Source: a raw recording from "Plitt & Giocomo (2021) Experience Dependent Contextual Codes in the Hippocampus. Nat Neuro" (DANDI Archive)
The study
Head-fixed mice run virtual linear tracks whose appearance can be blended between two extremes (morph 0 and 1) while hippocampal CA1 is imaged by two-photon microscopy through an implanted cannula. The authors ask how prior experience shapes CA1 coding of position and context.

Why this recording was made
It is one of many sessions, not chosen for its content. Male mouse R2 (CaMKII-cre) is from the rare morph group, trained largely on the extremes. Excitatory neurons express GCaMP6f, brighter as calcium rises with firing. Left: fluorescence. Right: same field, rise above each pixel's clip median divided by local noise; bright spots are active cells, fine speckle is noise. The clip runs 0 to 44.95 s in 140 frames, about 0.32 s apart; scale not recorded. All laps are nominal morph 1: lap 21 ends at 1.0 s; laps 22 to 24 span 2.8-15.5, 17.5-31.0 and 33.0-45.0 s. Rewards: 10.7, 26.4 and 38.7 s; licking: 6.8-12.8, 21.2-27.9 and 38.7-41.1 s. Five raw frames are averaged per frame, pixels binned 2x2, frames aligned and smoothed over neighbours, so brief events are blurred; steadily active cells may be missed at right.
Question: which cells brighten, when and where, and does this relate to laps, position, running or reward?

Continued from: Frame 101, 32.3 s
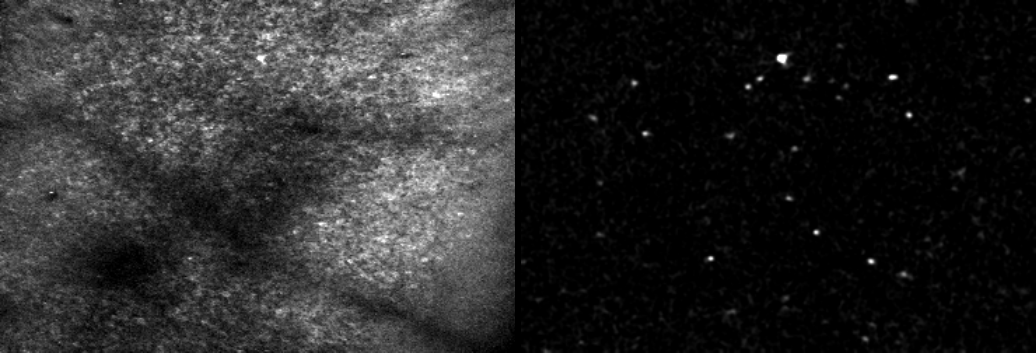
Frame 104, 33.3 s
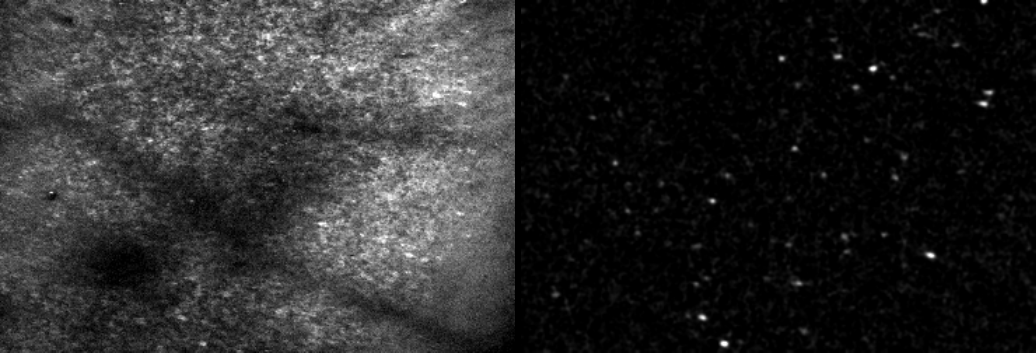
CA1 crosses into lap 24 by silencing its last gap cells and bringing back its familiar start-of-lap set. Several gap cells dim by 32.7 s, while two widely separated somata become strong then and hold through 33.0 s. By 33.3 s one of these is gone and the other faint. The very bright soma also fades to a weak signal, losing its apparent extensions first, as expected when calcium clears. This shared fall at track onset suggests a changed visual input; the mouse was already running at nearly 50 cm/s, so running onset is not the cause.

The new set is not triggered by the start alone: a margin cell and another soma are faint at 32.7 s and strong by 33.0 s. Others, including two close neighbours, become strong only at 33.3 s. One start cell fires at exactly the same place in the sheet at 2.9-3.6, 17.5-18.1 and 33.0 s onward, and about ten of the thirteen strong cells at 33.3 s had fired earlier in the clip, against one in 27 two seconds before. The map that was lost late in lap 23 is back. Neither licking nor reward occurs here.

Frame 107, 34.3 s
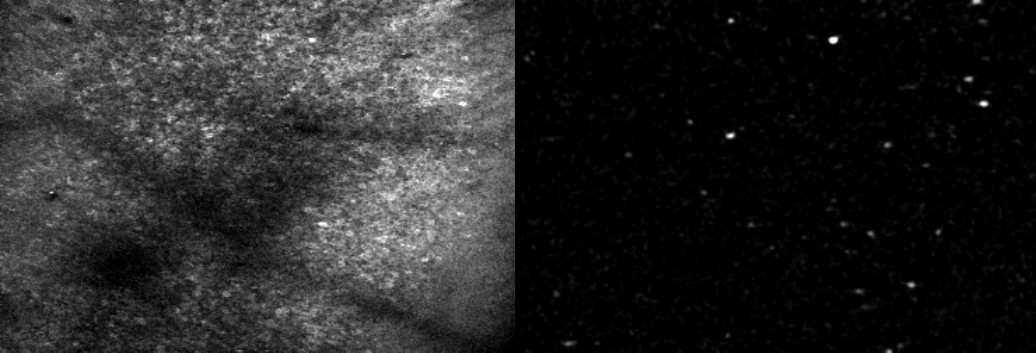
CA1 passes activity from its first start-of-lap cells to a smaller set within about a second of entering lap 24. Three strong cells on the far side of the sheet drop to faint signals by 33.6 s, while another soma holds until then and is lost by 34.0 s.

Replacement is staggered. One soma goes from near background at 33.3 s to strong at 33.6 s, and stays very bright through 34.3 s, as sustained or repeated firing would produce. Another, farther off, peaks at 34.0 s, and a third is faint then but strong by 34.3 s.

The close pair near the field margin splits: one cell intensifies to 34.0 s and remains bright, while its partner fades and a third neighbour rises. Adjacent cells therefore keep separate schedules, as expected if place fields are not ordered by anatomy in CA1 (PMC12933062).

Laps 22 and 23 also lost most of their start cells about this far in, and some of the same cells take part, which suits successive early-track place fields. The mouse was running at about 50 cm/s before and after the lap began, so running onset does not explain the change; licking and reward are absent.

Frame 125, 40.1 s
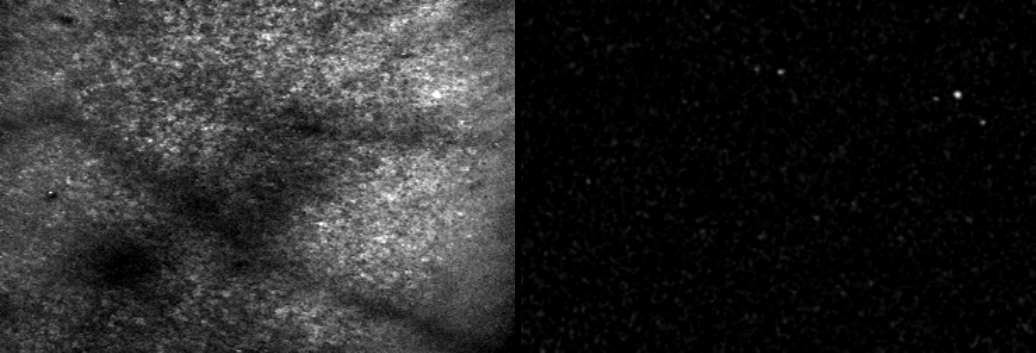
CA1 runs through the approach in lap 24 with familiar place cells and falls silent after reward, this time with licking delayed until reward itself. Most of the start set is gone by 35.2 s. Two distant cells active by then, one at the field margin, are strongest at about 36 s and weaker by 37.2 s. That margin cell also fired early in laps 22 and 23 at about the same distance. Two close neighbours surge at 37.2 s and are faint or gone by 38.2 s, suiting successive place fields. The cell that was brightest at 9.4 s and returned at 22-23 s is active again from 37.5 s, at 240-290 cm. In the earlier laps it fired during licking; now it fires before licking, so licking is not what drives it.

No extra wave precedes this reward: about 12 cells are strong at 36.2 s and eight at 38.2 s, mostly moderate. The two cells that were strong around both earlier rewards stay quiet, so delivery alone does not activate them. One soma dominates at 40.1 s; it rose within 0.4 s of reward and could respond to it or simply have a field there.

Activity then falls from about eight cells to none by 40.4 s as the mouse stops (mean 2 cm/s). A dip followed each earlier reward too, despite very different licking onsets, and was shallowest on lap 22. Loss of running drive is the likely cause.

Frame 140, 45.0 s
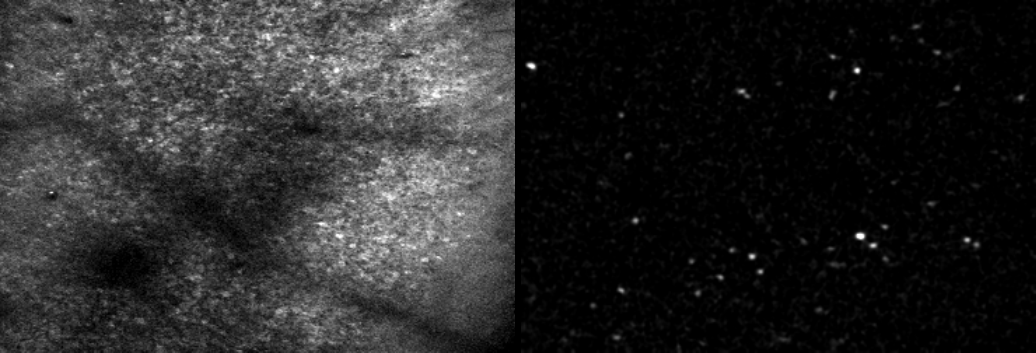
CA1 leaves the post-reward quiet by recruiting widely again once licking ends at 41.1 s, as it did in laps 22 and 23. The 40.1 s soma is lost by 40.7 s, where a single other cell stands out, but by 41.7 s about eight scattered somata are active and by 42.0 s about fourteen. The mouse has moved off again, at 37 and then 44 cm/s. Across the three laps this wave appears about half to one second after licking stops, but two to three seconds after reward. Leaving the reward site by running therefore fits better than a fixed reward delay.

The 41.7 s set is largely replaced by 42.7 s. Two cells are faint then, peak at 43.3 s and weaken by 44.0 s, while a third peaks at 44.0 s, as late-track place fields crossed in turn would produce. Part of the set repeats the same stretch of lap 22.

As lap 24 ends, a soma becomes bright beside two dimmer neighbours. The bright soma was also strong at the end of lap 21, and one neighbour fired at the ends of laps 21 and 22. None of them fired at the end of lap 23, although that lap had the same nominal track and a similar running speed. The lap-end code is therefore repeatable but was replaced on one lap, so position and running are not enough to determine it.

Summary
CA1 pyramidal cells pass activity between small, scattered sets, and GCaMP6f shows each cell's recent firing as a bright soma, typically for one to two seconds. Cells keep fixed places in the sheet, so sets can be compared between laps. The gap and early-track sequence is strikingly repeatable: the same cells fire at 1.9 and 16.5 s, at the three lap starts (about 3, 18 and 33 s) and over roughly the first 270 cm of laps 22, 23 and 24.

In lap 23 this order breaks. From about 23.3 s mostly new cells join, from 28 s few familiar cells remain, and by 31.4 s, in the gap, recruitment reaches its peak of about 30 strong cells, almost none seen earlier. Familiar gap cells return from 32.0 s, and the lap 24 start set is normal.

Around reward, recruitment widened beforehand in laps 22 (10.0-10.7 s) and 23 (23.3-26.5 s) but not in lap 24. Fewer cells stood out afterwards (11.3, 27.2-27.5 and 40.1-40.7 s), as the mouse slowed to 2-9 cm/s. Cells returned as it ran on.

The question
Individual cells brighten at particular positions and gap phases, and do so on repeated laps. Lap-end cells of laps 21, 22 and 24 partly coincide, but are silent at the end of lap 23. Recorded speed was near 50 cm/s through most lap starts and gaps, so running onset does not explain their turnover.

Running matters for amount: fewest cells are active when the mouse nearly stops, and the same post-reward fall occurs in other recordings of this dataset. Speed does not grade it, since the 31.4 s peak came at ordinary speed. Licking is not needed, as lap 24's approach cells fired before it. Two cells fired around the rewards of laps 22 and 23, at shifted positions, but not in lap 24, so approach, slowing or anticipatory licking suits them better than delivery.

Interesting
1. CA1 switched to a different set of cells for about nine seconds in lap 23 and then switched back, with no change in nominal track. The focal plane looked the same. The switch is well supported; its cause is a guess. In other mice, disengagement from a task reorganizes CA1 at matched running speed (PMC9076532), but this mouse was licking when the switch began. Test by decoding position and track identity on every lap, with pupil size.

2. CA1 quiets after reward despite different licking onsets. Stopping probably removes running-related drive; averaging could hide brief bursts. Test with unexpected rewards and field-potential recording for sharp-wave ripples.

3. The gap has its own repeatable code. Cells there recur after laps 21 and 22, and a few late in the gap after lap 23. Elapsed time and distance run are not separable at this steady speed. Test by varying gap duration and distance independently.

